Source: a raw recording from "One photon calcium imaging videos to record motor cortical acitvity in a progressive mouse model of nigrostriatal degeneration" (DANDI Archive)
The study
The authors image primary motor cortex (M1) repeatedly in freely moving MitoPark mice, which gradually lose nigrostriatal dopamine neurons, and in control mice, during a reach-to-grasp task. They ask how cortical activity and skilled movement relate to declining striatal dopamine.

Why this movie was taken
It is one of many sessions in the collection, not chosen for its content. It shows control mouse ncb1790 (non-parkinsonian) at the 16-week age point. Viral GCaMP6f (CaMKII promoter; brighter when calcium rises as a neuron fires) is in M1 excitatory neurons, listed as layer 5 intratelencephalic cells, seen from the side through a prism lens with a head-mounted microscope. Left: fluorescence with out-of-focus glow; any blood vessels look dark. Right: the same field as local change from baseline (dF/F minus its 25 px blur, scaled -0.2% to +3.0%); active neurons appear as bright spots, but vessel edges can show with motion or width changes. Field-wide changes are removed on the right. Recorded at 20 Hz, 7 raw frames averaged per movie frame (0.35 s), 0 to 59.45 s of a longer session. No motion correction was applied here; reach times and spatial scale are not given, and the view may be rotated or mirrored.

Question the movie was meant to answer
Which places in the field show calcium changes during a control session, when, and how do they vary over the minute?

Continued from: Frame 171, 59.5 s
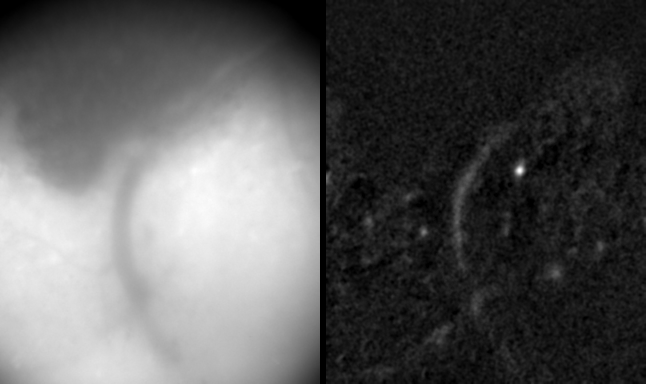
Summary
Layer 5 intratelencephalic neurons normally carry motor-related signals to other cortical areas and striatum. GCaMP6f reports their spiking through calcium, which rises with repeated spikes and falls as it is cleared. In this control patch, firing was sparse and passed between changing sets of neurons, mostly on the vessel's concave side, and several cells returned. One neuron fired repeatedly from about 5 to 17 s, partly alongside a close neighbour, and the same cell led again from 44 to 47 s. The neighbour led alone at 28 s. An upper-edge neuron flared at 2.8, 7.3, 17.8, 22 and 36 s, then stayed active from about 39 to 43 s. A lower neuron dominated from 17 to 26 s. Small groups came on nearly together at 12-13, 15, 17, 21.7 and 35 s, and most broke up cell by cell. The busiest stretch was near 41-42 s, with seven to ten sources at once. At 48-53 s one neuron across the vessel and two on the concave side rose in turn and declined together. A single strong neuron closed the minute. Bouts set separately in each cell explain much of this; shared input is possible but not established.

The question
The movie answers this partly. Compact calcium changes occurred mainly on the vessel's concave side (about 34 of 47 sources), with fewer across it and almost none in the dim region, where indicator may be lacking. The leading sources changed from the cell beside the column at 0.0 s, to two lower cells at 16.8 s, a far-side cell at 28.0 s, several scattered cells at 46.9 s and one neuron near the upper edge at 59.5 s. A typical source was active for about 5% of the minute, in bouts from under a second to many seconds. Unprocessed fluorescence also changed over the whole view, peaking near 14.3 s at about +2% and dipping near 26.2 s at about -1.5%; the local signal excludes this and its cause is unknown. Displacement of up to about one pixel makes weak signals and exact onsets unreliable. A later session from this mouse and another control mouse also showed mostly sparse, partly recurring activity and field-wide changes of similar size. Reach timing and comparison with MitoPark mice are beyond this movie.

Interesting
1. Several neurons were used repeatedly. After the tissue shift is allowed for, the leaders at 9 and 44 s lie within about one pixel of each other, as do the neighbour at 10.8 and 27.6 s and the final leader at 6.6, 24 and 58.8 s. I am confident that each is one source, though not that no close neighbour contributes. Recurring drive or high excitability could explain this. Cell extraction across the session would test how recurrence relates to reaching.

2. Cells recruited together often stopped separately, and the central pair exchanged the lead between 38.1 and 40.9 s, yet three distant cells declined in step after 51 s. Shared input combined with cell-specific excitability or inhibition could explain both. Near-joint onsets were at most slightly more common than with randomly shifted traces, so shared drive is uncertain. The same test over the whole session, then patterned optogenetic drive, could settle it.

3. Recruitment sometimes accompanied tissue displacement, as near 17 s and at 48-50 s, but over the minute new onsets were no more frequent when the tissue moved faster. Movement-related drive is therefore possible but unsupported here, and displacement can hide or mimic onsets. Synchronised behavioural video, head acceleration and a calcium-independent reference fluorophore could separate firing from motion.

